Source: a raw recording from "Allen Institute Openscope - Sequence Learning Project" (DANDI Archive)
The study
Head-fixed mice on a running wheel passively watch three 2 s natural movie clips (A, B, C) while a multi-plane two-photon microscope images four visual cortical areas at two depths each. Random-order sessions come before and after training sessions with the fixed order A-B-C. The study asks whether cortical neurons come to predict a learned sequence, and whether this is common to several areas.

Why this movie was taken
It is one recording of many, not chosen for what it shows. It is from a training session with no earlier one on record, 21 min in (repeats 214-224 of 500). Mouse 677038, awake, female, 102 days old (Cux2-CreERT2;Camk2a-tTA;Ai93), has GCaMP6f in upper-layer excitatory neurons, brighter when a cell fires. One plane of posteromedial visual cortex (PM), 269 µm deep. Left: fluorescence; right: the same field as dF/F against each pixel's median in this clip, 0 (black) to +55% (white). Clips follow back to back: A at -1.2 s, B at 0.8 s, C at 2.8 s, and so on. Running (3 s means) is 0-5 cm/s until about 21 s, then 1-52 cm/s. 142 frames over 59.26 s, each averaging 4 raw frames, so fast events are blurred; pixels 1.19 µm. Motion-corrected and smoothed; flickering speckle is noise.

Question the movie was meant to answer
Which cells in this field change brightness, when, and does this relate to clip identity, sequence position or running?

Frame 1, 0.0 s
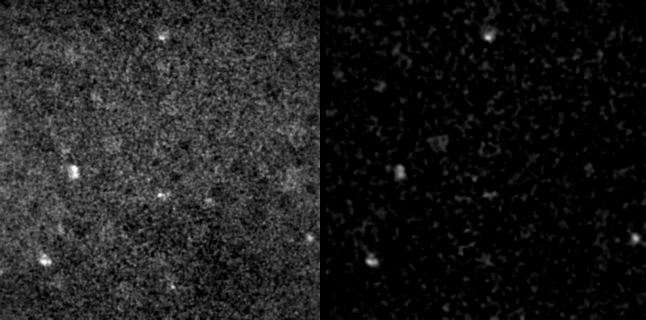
These are excitatory pyramidal-type neurons near the base of layer 2/3 in PM, a higher visual area that receives input from primary visual cortex and other regions. When such a neuron fires, calcium enters through voltage-gated channels and binds GCaMP6f, which brightens within tens of milliseconds and fades over several hundred. Brightness therefore reports recent spiking, not voltage or subthreshold input, and mainly bursts: in this mouse line only about 40% of single spikes were detected even at high resolution (PMC8060029). Upper-layer cells usually fire sparsely, and in other work running and arousal change their gain. The experiment asks whether repeating A-B-C teaches these cells to anticipate the next clip, so the useful evidence will be responses that recur at the same point of the cycle.

The network is now in a sparse state, 1.2 s into clip A, with the mouse almost still. Only four compact, roughly soma-sized sources stand clearly above their own median, by about 25-30%: one near the top, two on the left and one at the right edge. Each has probably spiked within the past second or so, although one frame cannot show whether this began during A or the preceding C. A small central source has a high resting signal and is raised only weakly, so whether it has fired is uncertain. Most other labelled cells appear quiet, which does not exclude single spikes; selectivity cannot yet be judged.

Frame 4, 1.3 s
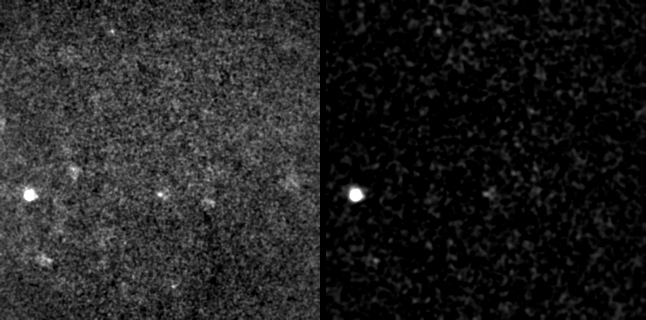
A new neuron near the left edge becomes the dominant active cell as the movie passes from clip A to B (0.8 s). It is only about 10% up at 0.4 s, then fills a compact, soma-sized spot at or above the +55% display limit at 0.8 s and stays there at 1.3 s. So large a rise probably reflects a burst of spikes, with calcium sustained by further firing or slow clearance. The small early rise suggests that firing began before B appeared, but each frame blurs about 0.4 s, and one occurrence cannot separate an answer to late A, anticipation of B, or spontaneous firing.

The four earlier cells fall silent in stages: the top and right-edge ones are almost gone by 0.4 s, the upper left one by 0.8 s, and the far bottom-left one is still clearing at 1.3 s, probably as calcium is removed. The central source also flickers weakly. Activity thus passes between few cells. The background lifts across the whole field at 1.3 s, but with no resolved somata joining in, so it is not population firing.

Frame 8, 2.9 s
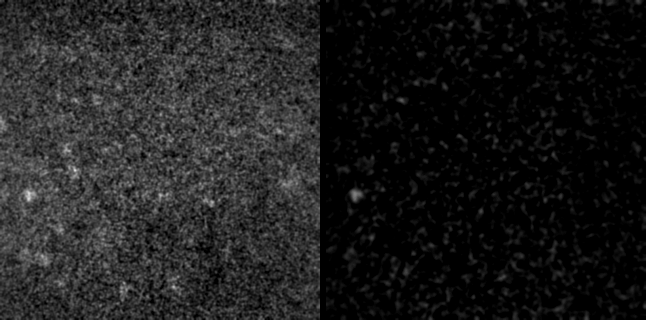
The left-edge neuron has stopped its strong firing and is clearing calcium through the rest of clip B, with no other cell taking over. Its dF/F falls from above the display limit at 1.3 s to a small bright spot at 1.7 s, changes little between 2.1 and 2.5 s, and is only a faint patch at 2.9 s. In other work GCaMP6f fades within several hundred milliseconds after one or a few spikes. A tail of about 1.6 s therefore suggests a large calcium load from a burst, probably with some later spikes slowing the decline.

The strong firing was thus confined to around the A-to-B switch, and the later part of B did not renew it. No neuron rises clearly at the switch to C (2.8 s), but only the start of C has been sampled. Several other somata stay visible in raw fluorescence while flat in dF/F, so they are labelled but near their resting level. Whether the left-edge cell fires again at the next A-to-B switch, near 6.8 s, will test whether it follows the sequence.

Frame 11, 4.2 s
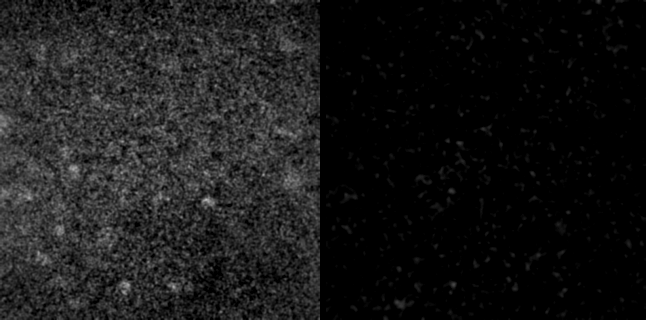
The population is nearly silent through the first 1.4 s of clip C. The left-edge neuron finishes clearing its calcium: its dF/F is a trace at 3.4 s and indistinguishable from background by 3.8 s. It shows no renewed rise, so C evokes no detectable response from it here.

Two weak candidates for new activity appear at 3.8 s. One is a soma-sized patch near the bottom left, fainter but still present at 4.2 s. The other is a cell above and to the left of the central source, raised only about 10% and fading at 4.2 s. Each may have fired one or a few spikes, but both are barely above the noise and need to recur in C. Other somata remain visible in raw fluorescence without a matching dF/F rise, so they report resting indicator rather than firing.

The background also dims across the field at 4.2 s. Vessel and tissue darken by similar amounts while the resting cells keep their position and contrast, so this is probably stray screen light or diffuse out-of-focus signal rather than a focus shift; it is not evidence that cells were inhibited.

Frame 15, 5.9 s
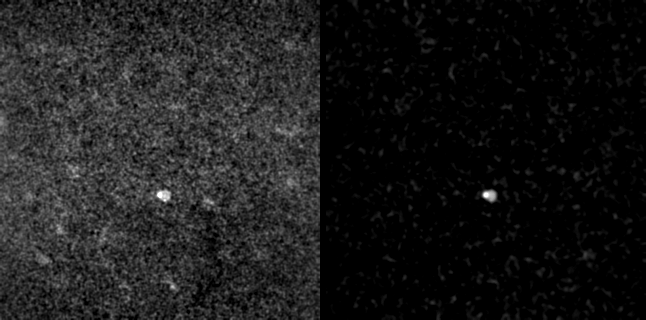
A new burst comes from the central neuron early in clip A, which began at 4.8 s. In dF/F it is at background at 5.0 s, saturates the display at 5.5 s, and at 5.9 s still fills a soma-sized spot. This probably reflects a burst starting within about 0.7 s of A's onset, with calcium still high or just beginning to clear.

The frame at 0.0 s sampled almost the same point of A, yet none of the four cells clearly active then stands out now, and the central cell was only weakly raised then. Responses to A are therefore variable at best, and the central cell needs another A to be tested.

The weak candidate near the bottom left brightens at 4.6 s and is gone by 5.0 s, which strengthens the case for a few spikes late in C. Two other cells, one toward the right and one on the left, rise weakly by about 15% at 5.0 s, as A begins, then fade. The field-wide background also lifts at 5.0 s only, without any movement of the resting cells, so it is unlikely to be tissue movement; these two local rises stand out above it.

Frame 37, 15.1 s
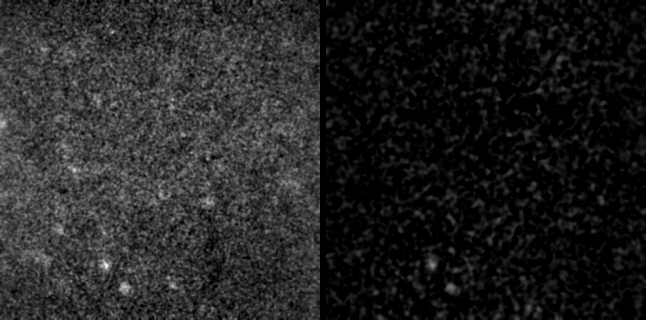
PM stays sparse while the mouse is nearly still, and its first repeat tests give mixed answers. The central neuron has cleared its burst, then rises again, much more weakly, at 11.3 s, 0.5 s into the next A (onset 10.8 s). It is at background at 10.9 s and indistinguishable from noise by 12.2 s. The phase matches its earlier burst, so it may respond to early A with variable gain, but two events do not prove this.

The left-edge neuron shows no rise at either later A-to-B switch (6.8 and 12.8 s). Its earlier burst was therefore not a reliable sequence response.

The cell above and to the left of the central neuron rises by about 16% at 10.1 s, 1.3 s into C; its faint rise at 3.8 s fell 1.0 s into C, which makes it a C candidate. A weak patch to the right of the centre, above the vessel, appears at 8.0 s and again at 13.9 s, both about 1.1 s into B.

A cell near the bottom left is clearly active late in B, at 14.3 s, and dims by 15.1 s as a close neighbour brightens just after C begins. The neighbour also had a faint rise during C at 10.1 s, so it is another weak candidate for C; shared input or chance could explain the pairing.

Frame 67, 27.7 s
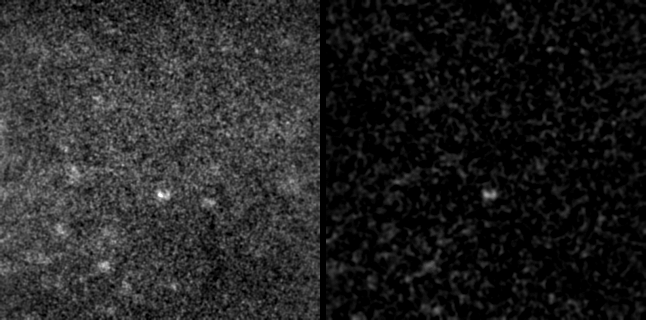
PM becomes briefly more active around the start of running, then returns to sparse firing while the mouse runs faster. Active sources rise from about one per frame to about four at 19-24 s, and fall to one or two by 24.8 s. The increase begins late in B, when a lower-left cell (20.2 s) and the right-side cell (20.6 s) burst while speed still averages about 5 cm/s, so it slightly precedes strong running. Arousal could explain the cluster, but it does not persist at 47 cm/s, and in other work running is often associated with lower activity in PM (PMC8967903).

The central neuron fires at 21.4-21.9 s, 0.6 s into C, again at 23.5 s, 0.7 s into A, and at 27.3-27.7 s, 0.5 s into C. It therefore answers early A and, now, early C, but not B; running may have added the C response. The cell above and to the left of it fires again at 21.9 s, 1.1 s into C, close to its earlier phase.

The right-edge source from the start fires at 18.1 s, 1.3 s into A, as at 0.0 s. The weak left source that rose as A began at 5.0 s rises again early in A, at 17.2 and 23.1 s.

The bottom-left pair is co-active late in C (22.7 s). Its neighbour then fades, while the first cell bursts into early A and decays by 24.8 s.

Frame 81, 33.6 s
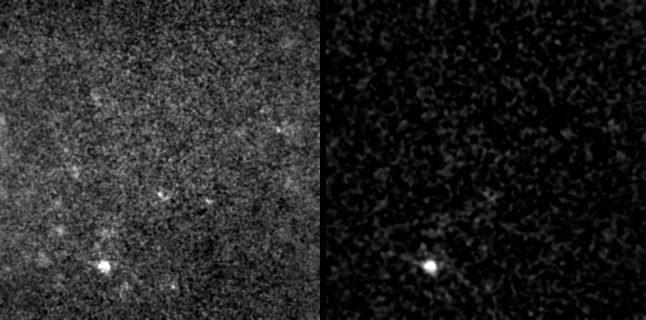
PM fires as a small coincident group in clip A and then gives way to a single strong cell in clip C. At 29.8 s, 1.0 s into A, the right-side neuron and the far bottom-left neuron both saturate dF/F, probably from bursts; the right-side cell starts first, by about 29.0-29.4 s. The bottom-left cell's calcium also outlines a thin process, probably a dendrite. It stays raised to 30.7 s while the right cell nearly clears, suggesting a larger load or later spikes.

The central neuron rises with them by about 32%, similar to its preceding rise in C, and more weakly at 33.2-33.6 s, 0.4-0.8 s into the next C. It thus remains responsive early in both A and C, with variable gain. The cell above and to the left of it rises again at 28.2 s, 1.4 s into C, repeating its C phase.

The lower-left burst at 33.6 s, 0.8 s into C, is the first cell of the bottom-left pair, not the neighbour that was a C candidate. It has fired before in late B, C and early A, so this does not mark a C preference.

The resolved somata are nearly silent at 31.5 s, in B. The background is bright then, lowering the apparent contrast of raw cells, but the resting cells keep their structure, so the silence is probably real. Activity stays sparse despite running.

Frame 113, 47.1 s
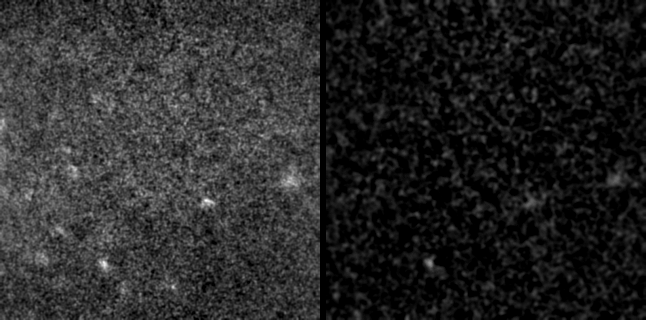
PM produces its largest event when a pyramidal neuron near the right edge fires an exceptionally strong burst late in clip A and into B. At 42.0 s its soma and dendrites are only faintly raised; by 42.4 s, 1.6 s into A and before B begins, soma and dendrites brighten together. Back-propagating spikes probably opened dendritic calcium channels, perhaps with local dendritic spikes. The dendrites are lost in noise by 44.1 s, while the soma stays saturated to 44.6 s and fades to a faint patch at 47.1 s. Thin processes clear calcium faster because of their high surface-to-volume ratio. This is one event during running, so it shows neither sequence coding nor a running effect.

The central neuron fires again early in A, at 35.7 and 41.6-42.0 s, and not in B. The cell above and to the left of it rises at 34.0 and 39.9 s, 1.1-1.2 s into two successive Cs, so it is the steadiest C cell so far; it shows nothing clear in the next C, near 46 s.

The first bottom-left cell is active almost continuously from 37.8 to 42.0 s, with a second burst at 40.3 s, and again at 45.8 s, so its firing spans B, C and A. Its neighbour rises once, at 34.5 s, late in C. The right-side cell bursts at 38.7-39.5 s across the B-to-C switch.

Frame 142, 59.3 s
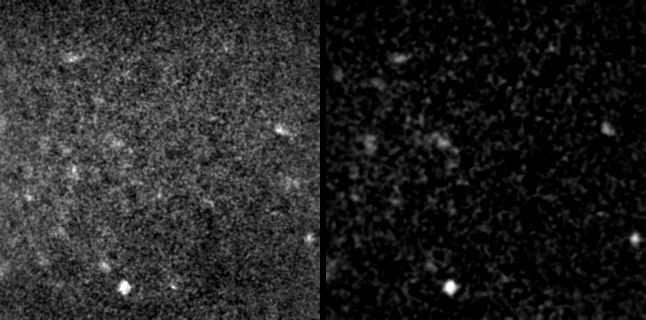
PM ends the clip with activity passing between small sets of neurons while the field stays sparse. An upper-left neuron bursts from late A into B (peak 48.3 s), unlike any of its earlier behaviour.

The central neuron remains strongly responsive early in both C and A: it fires at 51.3 s (0.5 s into C), 53.8 s (1.0 s into A) and 57.2-57.6 s (0.4-0.8 s into C), and stays quiet in B. The cell above and to the left of it fires its strongest burst at 52.1 s and rises again at 58.0 s, 1.3 and 1.2 s into C. It has now answered most C presentations at nearly the same delay, with variable strength.

Two sources, one near the top left and one at the right edge, are moderately active at 53.4 s and again at 59.3 s, 0.6 and 0.5 s into A. The right-edge one was also active in A at 0.0 and 18.1 s, so all its clear events fall in A, although most A presentations evoke none. The weak left source rises once more at 53.4 s.

Other cells fire apart: a left cell in B (55.5-55.9 s) and a lower-left burst with a weaker right-side cell late in B (56.3 s). The second cell of the bottom-left pair saturates dF/F at 58.4 s, late in C; its calcium persists into A, so that signal need not be an A response. The right-side cell's return at 59.3 s argues against strict B tuning. Responses locked to clip content are supported, but sequence prediction and running modulation remain unproven.

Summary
PM's upper-layer excitatory neurons fire sparsely, and single cells or small groups take turns. Spikes admit calcium, GCaMP6f brightens, and the signal fades as calcium is cleared, in about 1-2 s after bursts. Four somata were active at 0.0 s, a left-edge neuron burst at 0.8-1.3 s and did not repeat this, and the field was nearly silent by 2.9 s. A central neuron fired early in A (5.5, 11.3, 23.5, 29.8, 35.7, 41.6, 53.8 s) and, from 21 s on, early in C (21.4, 27.3, 51.3, 57.2 s). A cell above and to the left of it fired 1.1-1.4 s into seven of ten C presentations. More cells were active at 19-24 s, but sparse firing returned. A right-edge neuron filled its soma and dendrites with calcium from 42.4 s.

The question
Largely yes for which cells and when; partly for tuning. The cell above and to the left of the centre is locked to C (10.1, 21.9, 28.2, 34.0, 39.9, 52.1, 58.0 s) and never rises above about 10% in A or B. A cell at the matching place in the same mouse's random-order recording, ten days earlier, fired 1.1-1.4 s into all seven C presentations that could be followed, whatever came before. C's content, not its place in the sequence, probably drives it. A weak left source rises early in A (5.0, 17.2, 23.1, 53.4 s), and its match did so in three of four random-order A presentations. The central neuron answers A and C at similar delays but not B; it was out of plane in the random-order recording. A source at the right edge was clearly active only in A (0.0, 18.1, 53.4, 59.3 s), with many misses. Fixed order confounds clip with position within this recording, and no cell shows prediction. Active sources rose from about one to four per frame at 19-24 s, beginning before fast running, then fell to about 1.6 while running continued; one onset leaves running unresolved. The field-wide brightening in B and dimming late in A repeat with each clip, in both orders, and add nearly equally to vessel and tissue, so they are probably stray screen light or diffuse signal rather than defocus or population firing.

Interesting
1. The C-locked cell keeps its delay while its size varies from about 13 to 42%. In V1, movie responses are episodes that are stable in time but unstable in gain across weeks (PMC8397750); here gain varies within a minute. Confidence is high for the timing, moderate that it is the same cell in both sessions. Test over all 500 repeats, and by omitting or substituting C.

2. The first bottom-left cell fires in a slow episode: after weaker events from about 14 s, strong ones cluster at about 22-47 s across B, C and A, then it is nearly silent until 58.8 s, although running continues. Its excitability or input may drift independently of clip. Confidence is moderate for the pattern, low for the cause. Test across the whole session against pupil size and speed.

3. The right-edge neuron's dendrites brighten with its soma at 42.4 s, unlike most events. This could reflect back-propagating spikes or local dendritic spikes, though bright somata also make processes easier to see. Confidence is high that calcium rose in the dendrites, low for mechanism. Faster dendritic imaging, with NMDA-receptor blockade, could distinguish these.

